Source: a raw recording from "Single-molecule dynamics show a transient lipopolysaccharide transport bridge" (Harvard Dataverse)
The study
The authors label one subunit at a time (LptA, B, C, D or E) of the machine that carries lipopolysaccharide from the inner to the outer membrane, and film single molecules in bacteria (inferred to be live Escherichia coli). Some sets alter LptC or LptA expression, or inhibit LpxC.

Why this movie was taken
It is one of many tracking recordings, collected to compare labelled LptC with and without arabinose-induced extra wild-type LptC. This is the uninduced control (no arabinose). Grey spots are labelled LptC, an inner-membrane-anchored subunit; tag and dye are unknown. Cell outlines are not shown. TIRF lights only the cell side next to the coverslip. One panel: 150 frames, 0.10 s apart, 0 to 15.2 s, the start of a 41 s recording; no stimulus during it. The 30.7 µm square is a spot-rich crop, enlarged 2x (0.080 µm per pixel), lightly smoothed, with a static background subtracted and fixed contrast; no bleach or drift correction. Brightness and spot counts cannot be compared between movies. Spots may vanish by bleaching, blinking or leaving the lit zone; some may be dye on the glass.

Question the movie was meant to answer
How do individual labelled LptC molecules behave over time, moving or staying in place, when extra LptC is not induced?

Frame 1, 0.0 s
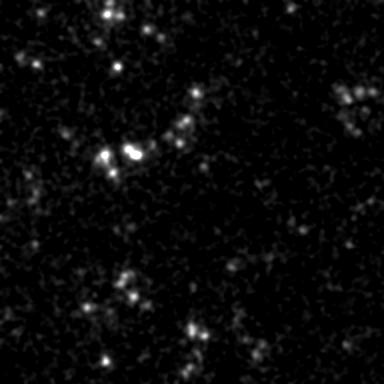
LptC is one link in the machine that moves lipopolysaccharide (LPS) from the inner membrane, across the periplasm, to the cell surface. In work on E. coli, the ATPase LptB drives LptF and LptG to extract LPS from the inner membrane. LptC, anchored there by a single helix, passes it to LptA, and LptA forms a periplasmic bridge to LptD and LptE in the outer membrane. A bridged LptC is tied to the nearly immobile outer-membrane partner and should stay put, whereas LptC alone or only in the inner-membrane complex should drift within that membrane. Motion is therefore a clue to assembly, and this uninduced control shows it without added LptC competing for partners.

At this moment labelled LptC is sparse enough to resolve many single spots. Several lie in groups about 3 to 4 µm across, probably each one or a few bacteria, with dark gaps between. The brightest patch, two merged spots, probably holds several molecules too close to separate. Isolated compact spots could be LptC in a cell or dye on glass. Sharp spots suggest little movement during the exposure, but slow diffusion would look the same, so one frame cannot separate bridged from free LptC.

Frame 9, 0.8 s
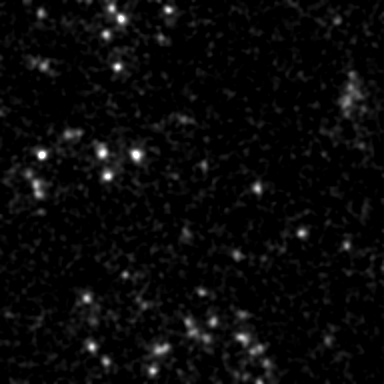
LptC now separates into long-lived still spots and a changeable population, as expected if some molecules are tethered and others drift in the inner membrane. In the bright left-centre group, one spot holds its position to within a fraction of a spot width for about 0.5 s, while its lower neighbour creeps only about 0.4 µm over the whole interval. That fits LptC held by a bridge, though slow or confined complexes are not excluded.

Both members of the merged bright pair fade within about 0.4 s. The right one lingers as a faint spot that wanders about 0.35 µm, LptC flashes roughly 1.5 µm beyond it at 0.6 s, and a bright spot is now back within 0.2 µm of the starting place. A slow molecule that blinked could do this, but so could a second molecule arriving, so the return does not show a tether. A lone spot above the group never moves. It could be bridged LptC or dye on the glass.

In the upper-right group, probably one or two bacteria, and in the lower groups, spots blur and rearrange from frame to frame within limited areas. This suggests unbridged LptC diffusing in the membrane, but crowding and blinking prevent reliable matching of individual molecules.

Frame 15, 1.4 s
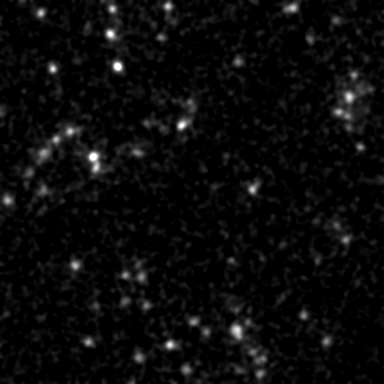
Some LptC stays fixed while much of it keeps moving, as expected if bridged and membrane-diffusing molecules coexist. The lone spot above the left-centre group has not moved detectably since the start, so it is either firmly tethered LptC or dye on glass.

In the group itself, the brightest LptC spot, followed as one molecule, shifts about 0.7 to 0.8 µm in 0.6 s, although it nearly pauses from 1.0 to 1.2 s. This weakens my earlier reading of a bridge-held spot here: slow or intermittently confined diffusion, or a change of molecule, fits as well. Its new lower neighbour appears to jump about 0.6 µm between the last two frames, too far for a stable tether if it is one molecule.

The bright spots on either side dim sharply after 0.9 s, probably through bleaching, blinking or faster motion blurring the signal. LptC in the upper-right group still reshuffles within the same few micrometres, consistent with diffusion confined by a cell's membrane.

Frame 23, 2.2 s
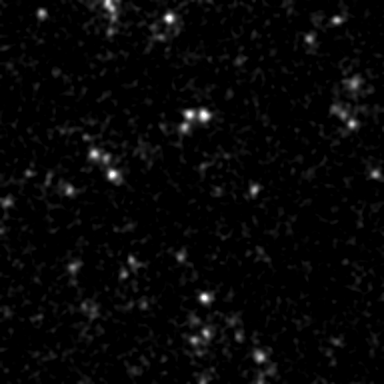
LptC in the left-centre group seems to pass from drifting to a held state, as expected if a mobile complex becomes tethered. Its brightest spot shifts about 0.3 µm between 1.5 and 1.7 s, then stays within about 0.05 µm until now. Engagement with an LptA bridge could do this, but so could brief confinement or a different molecule taking its place, since the spot also dims at the shift. Below it, LptC shows at 2.0 s, fades to a smear at 2.1 s and is back brighter within about 0.3 µm by now, so one slow molecule probably blinked, although a dark dye could have switched on.

In the centre, a compact spot brightens at 2.1 s, then three distinct spots appear, two about 1.2 µm apart. Overlapping LptC molecules probably separated or blinked; this need not mean a complex broke up.

The lone fixed spot stays put through 1.8 s, dims abruptly and is gone now, consistent with bleaching or blinking but not telling bridge from dye. The upper-right group keeps rearranging within its bounds.

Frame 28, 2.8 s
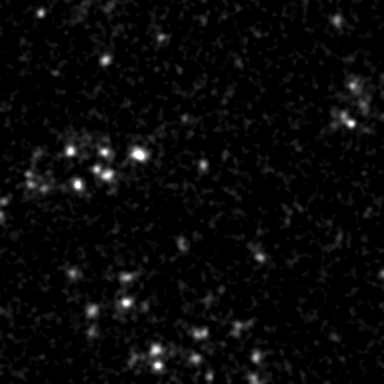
LptC now shows clearer signs of lasting tethers, even in the upper-right group that I described as only rearranging. One spot at that group's lower edge stays within about 0.1 µm throughout while its neighbours flicker and shift, as expected if bridged and mobile LptC share a cell, though a confined complex would look similar.

In the left-centre group, the spot I called held dims by 2.3 s and can no longer be traced, so the drift-to-tether reading gains no support. Nearby, three spots keep nearly the same arrangement from 2.6 s, trading brightness while moving at most about 0.2 µm. Fluctuating fluorescence from slow or tethered molecules explains this better than free diffusion. To their right, a signal appears at 2.3 s and becomes an intense, elongated spot that barely moves, so several LptC molecules probably overlap there.

The central trio collapses to one dimming patch and is gone by 2.6 s, through bleaching, blinking or departure. This does not show that a bridge broke.

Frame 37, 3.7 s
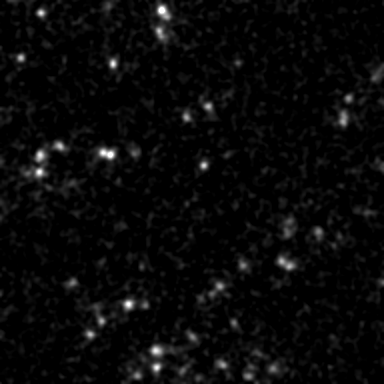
LptC in the left-centre group now gives the clearest case of a still molecule starting to move. The lowest bright spot holds within about 0.2 µm until 3.1 s, creeps roughly 0.9 µm toward the group's edge by 3.5 s, then is lost. Release from an LptA bridge could do this, but so could leaving a confining patch or a second molecule replacing the first. Above the group, where the lone spot had vanished, LptC now wanders over about 0.6 µm and comes within about 0.3 µm of the old site. A small cell probably lies there, so the lone spot is less likely to have been dye on glass.

Two LptC spots in the lower-left group, about 1.5 µm apart, trade brightness at almost fixed sites. One stays within about 0.2 µm throughout, as expected of tethered molecules with flickering dyes. Near the top edge, one LptC spot shifts only about 0.4 µm from 3.4 to 3.6 s while a second lights up about 0.7 µm from it at 3.5 s and stays put, so brightness switches between two slow or held molecules.

The intense left-centre spot fades over several frames, supporting multiple overlapping molecules that bleach, blink or separate. In the upper-right group, the spot I called lasting has either shifted about 0.6 µm or been replaced by its neighbour, so that tether reading weakens.

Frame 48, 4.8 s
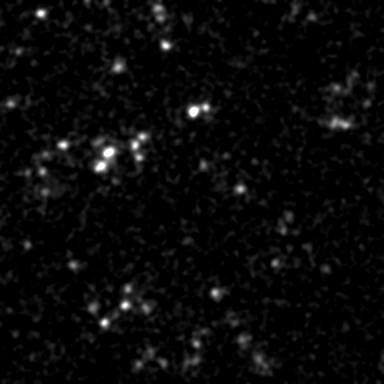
LptC now gives two better candidates for a drifting molecule becoming held. Near the top edge, LptC advances about 1.2 µm inward over successive frames from 3.9 to 4.3 s, then stays within about 0.1 µm until now. In the centre, a spot lies about 0.6 µm from its possible 3.7 s predecessor at 3.9 s, then holds just as tightly for 0.9 s. In E. coli the inner-membrane protein TatA diffuses at about 0.13 µm²/s [PMC4276291], or roughly 0.7 µm in that time, so capture by an LptA bridge is plausible. However, TonB stays confined within a radius of about 0.27 µm [PMC5147803], so local confinement is a real alternative, as is a replacement molecule.

In the lower-left group, the still spot lasts through this interval within about 0.3 µm, strengthening its tether reading. Above the left-centre group, LptC does the reverse, holding from 4.1 to 4.4 s and then creeping about 0.5 µm as it blurs.

The left-centre group regains two intense spots near earlier sites, probably overlapping or blinking molecules. The lone top-left spot has stayed lit and unmoved since the start, and no other LptC comes near it, so it is probably dye on glass.

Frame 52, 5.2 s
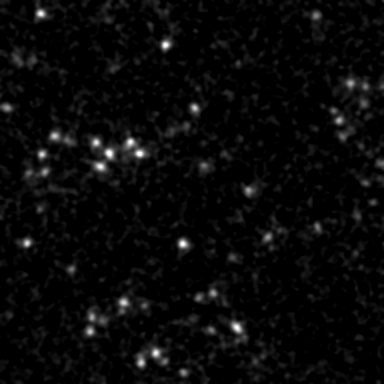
LptC in the left-centre group still behaves as if held. Two bright spots stay within about 0.2 to 0.3 µm throughout while the upper one loses much of its intensity. Multiple molecules at one site, some bleaching or blinking, would explain this. A third spot vanishes at 5.0 s and returns at nearly the same place, favouring blinking over release. The main lower-left spot likewise fades for two frames, then reappears within about 0.3 µm, though a different molecule could have arrived.

The central capture candidate now gives way. The intense spot keeps its site until 5.0 s, then shifts about 0.5 µm at 5.1 s as a faint line of signal extends up to 3 µm from it, and by now it is dimmer and lies about 0.3 µm from its old place. One membrane protein is unlikely to cover 3 µm in 0.1 s, so several LptC molecules probably contribute, and the reading of one newly tethered molecule weakens.

The spot near the top edge, my other capture candidate, remains fixed, taking its hold to about 0.9 s.

Below the centre, LptC or dye on glass appears at 5.0 s and stays still.

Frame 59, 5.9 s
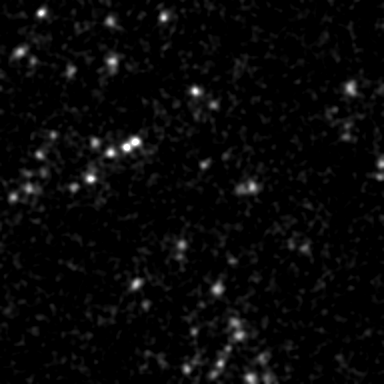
LptC right of centre now holds a site, although it was probably not seen settling there. Signal lies at two points about 0.4 µm apart at 5.3 s, then the spot at the second point stays within roughly 0.15 µm from 5.4 s. The hold fits an LptA bridge or confinement, but a newly lit molecule explains its start at least as well as a moving one being captured. A dimmer spot nearer the centre, just below the central row, also stays within about 0.1 µm. It has kept that site since the start with no other LptC near it, so dye on glass is likely.

In the left-centre group, one site brightens and resolves into two spots about 0.8 µm apart, so a second LptC probably arrived or lit up. Below it, LptC pauses at 5.4 to 5.5 s, then appears about 0.9 µm farther out by now. A second spot at 5.7 s means this need not be release.

Near the top edge, a spot vanishes after 5.5 s and returns at the same site, favouring blinking. The spot I called still below the centre wanders about 0.4 µm and gains a companion, so a single dye on glass now fits less well. The lower-left group mostly goes dark, through bleaching, blinking or departure.

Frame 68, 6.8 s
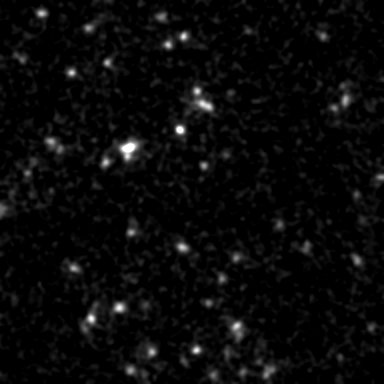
LptC keeps exchanging in the crowded groups, while the steadiest spot in view is probably not LptC in a cell. The dim spot just below the central row stays within about 0.1 µm, as it has since 0.0 s apart from a dim spell at about 1.3 to 2.6 s. No other LptC has come within about 1.5 µm of it, so dye on glass explains it better than a bridge, and its stillness excludes stage drift as a source of motion elsewhere. The spot right of centre holds until 6.3 s, then is missing by 6.5 s without clear drift, favouring bleaching or blinking over observed release.

In the left-centre group, LptC stays at one site through 6.3 s, then a bright spot appears about 1.7 µm away and stays put. That is probably another molecule, not a released one. The nearby close pair merges into an intense, elongated signal; overlap explains this without requiring LptC subunits to bind each other.

Toward the centre, LptC spots line up over several micrometres at 6.3 s, probably along one or more cells. From this row, a bright spot emerges by 6.7 s and stays still, through slowing or switching on.

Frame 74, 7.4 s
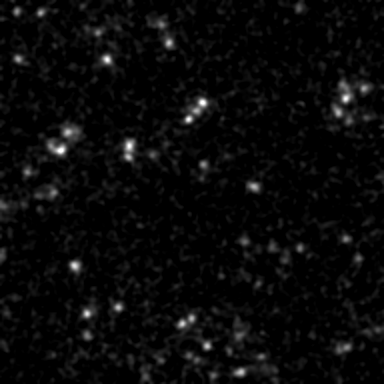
LptC in the left-centre group shows fluorescence blinking more clearly than release from bridges. Its merged bright signal resolves into three spots within about 0.7 µm at 6.9 s, so several molecules share this small area. Only a faint smear remains at 7.2 s, yet bright signal returns and two spots are back within about 0.15 µm of their 7.1 s sites by now. Replacement by other molecules remains possible. Farther left, two close pairs brighten together at 7.2 s and nearly keep their arrangement to 7.3 s. Mobile LptC may have slowed, or dark dyes switched on.

The still spot that emerged from the central row holds within about 0.2 µm until 7.0 s, then is gone by 7.1 s. That favours bleaching or blinking, though an unseen fast departure is possible.

The upper-right group now contains a good tether candidate. One LptC spot there, near one site since 6.4 s, stays within about 0.15 µm to the end, roughly 1 s in all, while its neighbours rearrange. A bridge or strong confinement would hold it this way. The dim spot below the central row also stays fixed, but dye on glass explains it better.

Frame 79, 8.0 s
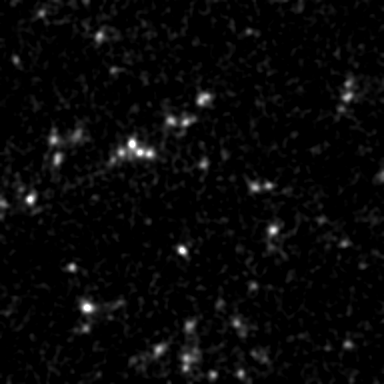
LptC now holds several sites within one small area, as expected if tethered complexes share a cell or adjoining cells. Between the left-centre group and the central row, the brightest spot stays within about 0.3 µm throughout. One neighbour does the same while brightening, and another appears at 7.7 s and keeps its place. A fourth bright spot beside them also appears at 7.7 s, holds within about 0.1 µm until 7.9 s and fades where it stands. Its dye probably bleached or blinked. The new spot about 0.8 µm away at the end need not be the same molecule released.

In the lower-left group, one spot disappears at 7.8 s and returns near its site, again favouring blinking. LptC in the central row redistributes and streaks at 7.9 s, suggesting mobile molecules.

A lone spot below the centre switches on at 7.7 s, then hardly moves. It lies within about 0.5 µm of where LptC wandered between 5.0 and 6.8 s, so LptC in a small cell is likelier than dye on glass. The dim spot below the central row has still not moved, which fits dye on glass.

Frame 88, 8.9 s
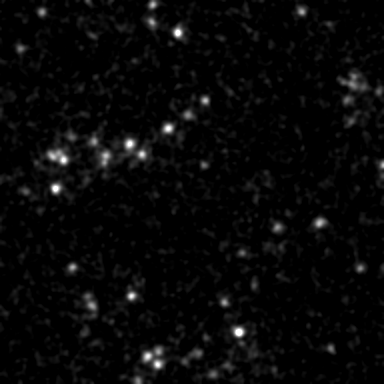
LptC again shows long holds beside movement, as expected of tethered and membrane-mobile pools. Between the left-centre group and the central row, the brightest spot stays within about 0.2 µm, extending its hold to roughly 1.4 s. Its right neighbour holds less tightly as its brightness fluctuates. To its left, signal jumps about 0.9 µm by 8.4 s, vanishes, then returns near that new site, so blinking or replacement complicates any claim of release.

Below the left-centre group, a spot blurs by 8.6 s just as a second, about 1.9 µm away, begins to glow. The second is sharp by 8.7 s and still in place now. Both are lit at 8.6 s, so a newly lit molecule is at least as likely as fast LptC being captured, and so short a hold cannot establish a tether.

Near the top edge, LptC newly lit at 8.3 s creeps about 0.7 µm after 8.4 s, favouring slow diffusion. The lone spot below the centre dims at 8.3 s and is lost by 8.5 s, shifting up to 0.4 µm as it fades, which suits mobile LptC slightly better than dye on glass.

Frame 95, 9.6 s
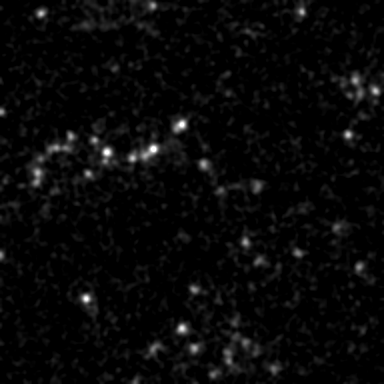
LptC below the left-centre group now shows a firm hold where I called the time too short. The sharp spot stays within about 0.1 µm until 9.5 s, stretching its hold to roughly 0.8 s, and is gone at 9.6 s without drifting off first. Engagement with an LptA bridge would hold it this way, and bleaching or blinking probably ended the signal. It lit up while the earlier blurred spot was still visible, so the hold does not show capture of a moving molecule, and confinement remains possible.

The brightest LptC toward the central row does the opposite. Followed as one molecule, it drifts about 1 µm after its long hold, broadening and dimming by 9.6 s. This could be release or a slow complex, but at 9.4 s it looks double, so overlapping molecules could mimic the drift. To its right, LptC fades to a faint smear, then a bright spot about 1 µm away holds within 0.2 µm from 9.1 s.

The central row goes dark and relights near its earlier sites. The lone top-left spot remains fixed, in keeping with dye on glass.

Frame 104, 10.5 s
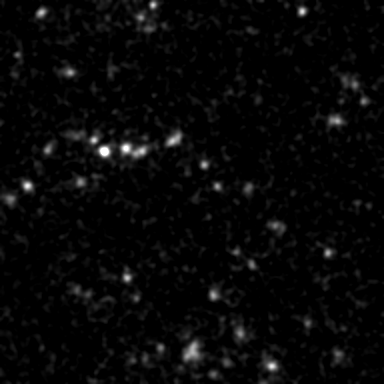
LptC in the left-centre group now gives one of the tightest holds in a crowded area. Its brightest spot settles by 9.8 s and stays within about 0.05 µm to the end, while a neighbour about 1.2 µm away flickers but keeps its site within about 0.1 µm throughout. Bridges to the outer membrane would pin LptC this way; strong confinement could too. A second spot flashes beside the bright one at 10.2 s, and by 10.4 s the held spot is brighter, so another molecule may have joined it. The bright spot to the right holds within about 0.4 µm, then creeps 0.4 µm inward and dims after 10.2 s, as a slow or released complex might.

In the lower-left group, LptC drifts about 0.6 µm from 10.0 to 10.3 s and dims, while a second spot, lit about 1.9 µm away at 10.1 s, brightens and stays within about 0.15 µm. The first remains faintly visible, so the switch in brightness is not a jump of one molecule.

Near the top edge, newly lit LptC holds for about 0.4 s, then only a smear remains, consistent with mobile molecules there.

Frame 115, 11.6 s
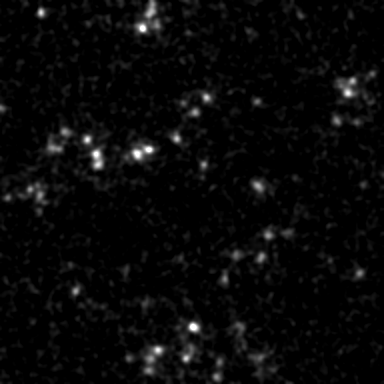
LptC at the left end of the central row now gives the steadiest hold of this interval. Its signal sharpens from an elongated patch by 10.7 s, then stays within about 0.15 µm for 0.9 s, as expected of a molecule pinned by a bridge, although confinement would look similar.

In the left-centre group, the neighbour I called held keeps its site within about 0.1 µm until 11.0 s, roughly 1.7 s in all. Other LptC lights up about 0.6 to 0.7 µm away at 11.1 s and stays there while signal near the old site continues, so a second molecule explains this better than release and recapture. The very bright spot beside it dims to a faint pair by 10.9 s, brightens within about 0.3 µm, and ends as two spots about 0.8 µm apart, so it probably contained several blinking or slowly moving molecules.

Near the top edge, LptC lights up at three sites that largely persist from 11.0 to 11.4 s, while one creeps about 0.5 µm, favouring slow or confined complexes over free diffusion. The upper-right group fades, then relights from 11.3 s, its main spot holding one site.

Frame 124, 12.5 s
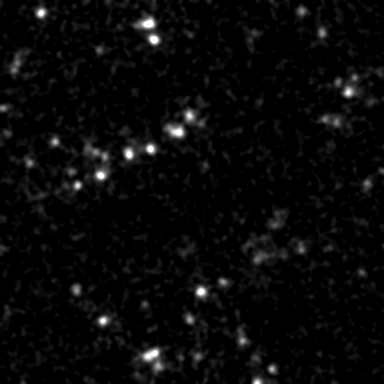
LptC in the upper-right group now gives one of the firmest holds so far. Its brightest spot stays within about 0.15 µm throughout, taking a hold begun at 11.3 s to about 1.2 s while dimmer neighbours flicker and shift. A bridge would pin it this way, though strong confinement would too.

Beside the left-centre group, LptC gives one of the better drift-then-hold sequences. In the close bright pair, the left spot moves away from its partner, about 0.7 µm by 11.9 s, then stays within roughly 0.2 µm to the end. Its partner hardly moves, within about 0.15 µm for the full 0.9 s, so stage drift cannot explain the separation. Capture of a mobile complex by an LptA bridge is possible, but so is confinement or exchange between overlapping dyes.

The molecule at the left end of the central row extends its hold to about 1.5 s, blurs at 12.4 s, then a bright elongated signal lies roughly 0.5 µm away. Release would fit, though the elongated shape suggests more than one LptC.

In the left-centre group, a spot dims at 12.2 s and returns within about 0.4 µm, probably blinking. Below the centre, LptC signals break into dim smears, favouring mobile molecules, while two lower-left spots, one newly lit, stay fixed as bridged LptC or dye on glass would.

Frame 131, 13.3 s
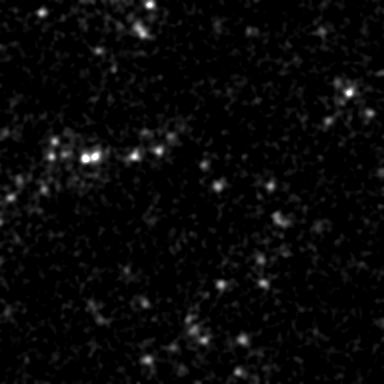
LptC beside the left-centre group now gives a clearer hold-then-move sequence. The pair's right-hand member stays within about 0.1 µm until 12.9 s, dims, then shifts roughly 0.6 µm by now, while its partner, elongated as if doubled, creeps about 0.5 µm the same way. Fixed spots elsewhere rule out stage drift. Release from a bridge would fit, but both moving together suggests slow inner-membrane complexes, or movement of the cell itself, so the earlier capture and tether readings for this pair weaken.

LptC in the upper-right group looks properly held: its brightest spot stays within about 0.2 µm throughout, while a neighbour lit by 13.1 s creeps about 0.5 µm. In the left-centre group, two bright spots 0.75 µm apart keep their places from 13.1 s as the dimmer one brightens, favouring newly lit or slowed molecules.

Held spots near the top edge and in the lower-left group vanish after 12.9 s without visible drift, probably by bleaching or blinking.

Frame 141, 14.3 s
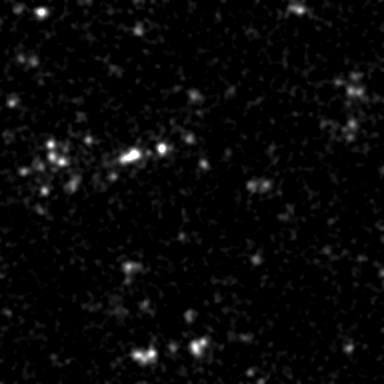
LptC between the left-centre group and the central row now completes a stop-and-go sequence. The bright spot that began moving after 12.9 s advances about another 0.4 µm by 13.6 s, roughly 0.9 µm in all, then stays within 0.1 µm to the end. Its intermediate positions lie mostly in order along the row, so one moving molecule fits better than exchange, and an LptA bridge could pin it at the new site, though confinement remains possible. Its next neighbour outward, lit by 13.5 s, drifts roughly 0.6 µm in half a second and breaks up into smears by 14.1 s. One pinned beside one wandering argues against whole-cell motion, which I raised for this pair.

In the left-centre group, the brighter of the two spots keeps its site within 0.1 µm until 14.1 s, dims and is gone now without drifting, so its dye probably bleached or blinked. LptC to its right appears as an intense, elongated signal, probably overlapping molecules.

The held upper-right spot vanishes by 13.8 s after about 2.4 s at its site; two dim spots now flank it, through blinking or new arrivals.

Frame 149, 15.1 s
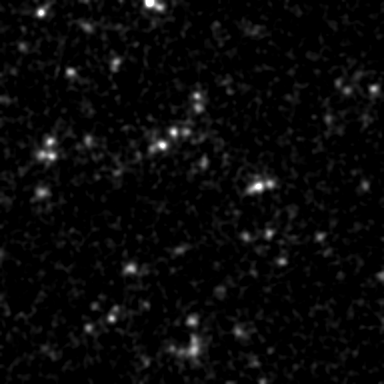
LptC beside the left-centre group shows tethered and separable molecules side by side as the clip ends. The bright spot that had settled there, if it is the same one, stays within about 0.05 µm until 14.8 s, taking its tight hold to roughly 1.2 s, then dims and shifts about 0.25 µm. That favours an LptA bridge or strong confinement, and the late step is too small to call release. The elongated signal beside it divides into two spots about 1.2 µm apart by 14.8 s and is gone by 15.1 s, supporting overlapping molecules that separate, bleach or blink.

In the left-centre group, two LptC spots keep their sites within about 0.25 µm throughout, and a third, lit by 14.7 s, does likewise. A lower-left spot also holds while brightening and then dimming.

Right of centre, brightness switches between two neighbouring sites, so the apparent 0.8 µm jump is probably exchange. Overall, uninduced LptC looks mixed, but blinking and crowding prevent estimating the bridged fraction.

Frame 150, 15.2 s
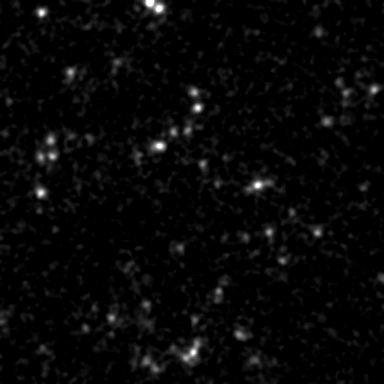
LptC barely redistributes in this last 0.1 s, and most of the change is in fluorescence. That is too short to sort tethered from mobile molecules, because a typical inner-membrane protein would move only a few tenths of a micrometre in one step.

The three close LptC spots in the left-centre group each stay within about 0.2 µm, adding one consistent step to their hold, while the spot below them sharpens in place. Toward the central row, the brightest spot appears to shift about 0.25 µm, but its dim neighbour merges with it, so overlap could account for the shift.

A bright spot above the lower-left group drops to a faint smear within one frame, through bleaching, blinking or faster motion; release from a bridge cannot be inferred. Right of centre, the main spot stays while its neighbour fades, which supports the exchange of brightness I described there. The lone top-left spot has now stayed lit within about 0.1 µm for the whole 15.2 s, with no mobile LptC near it, so it is probably dye on glass, and stage drift did not cause the movements seen elsewhere.

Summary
LptC is anchored in the inner membrane and passes LPS from the LptB/F/G extractor to LptA. In other E. coli work, LptA forms a bridge to LptD/E in the outer membrane. A bridged LptC should stay still, and an unbridged one should drift.

Here LptC shows both behaviours from the start. Some spots in crowded groups hold to within about 0.05–0.2 µm for 0.5–2.4 s: in the upper-right group from 11.3 to 13.7 s, and in the left-centre group from 9.8 to 10.5 s. Others creep 0.5–1 µm or smear, as at the top edge at 3.9–4.3 s. A few seem to switch. The top-edge molecule then holds for about a second. Beside the left-centre group, one bright spot holds from 11.6 to 12.9 s, moves 0.9 µm in about 0.6 s and holds again from 13.6 to 14.8 s. Averaged over 15 s, LptC positions trace rods joined end to end, so the groups are touching bacteria and their spots rearrange within cell bounds. Visible spots fall by only about a fifth, and many vanish in place or relight nearby, so blinking and replacement cause much of the change.

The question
This movie answers it partly. Without extra LptC, individual molecules probably form a mixture, with some staying in place, others drifting, and a few perhaps switching. For spots followed over at least six frames, mean-square displacement rises from about 0.03 µm² at 0.1 s to 0.15 µm² at 1 s, levelling off as confinement or mixed mobility would make it. Three nearly fixed spots stay near 0.006 µm². About a fifth of 0.7 s stretches are as still as those spots.

Holding does not prove bridging, because other confinement looks similar: TonB stays within a radius of about 0.27 µm [PMC5147803]. Apparent switches may be exchanges between molecules, fast LptC is under-counted because its tracks break, and subtracting a static background may weaken still spots. The movie gives neither a bridged fraction nor bridge lifetimes, and cannot show what induction changes.

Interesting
1. Two isolated spots, at the top left and just below the central row, keep their sites to within about 0.15 µm for 15 s, with no other LptC detected within 1.5 µm. They are probably dye on glass, with moderate to high confidence, and serve as markers of zero motion. In a sister uninduced recording with cell outlines, about 30% of bright detections fell outside cells. Unlabelled cells exposed to the dye would test this.

2. LptC may pause for about a second between movements (4.3–5.4, 11.6–12.9 and 13.6–14.8 s). This could mean transient bridge capture, with low to moderate confidence. Sparser labelling, a steadier dye and tracking during LptA depletion would test it: pauses should become rarer if bridges cause them.

3. LptC sites often lie within 1 µm of each other, as in the left-centre group at 6.9 and 15.2 s. Bridges may cluster, perhaps where LptD is concentrated, but crowding in touching cells could explain it. The proximity is clear, but biological clustering is uncertain. Two-colour LptC and LptD imaging with outlines, compared with randomised positions, would test it.

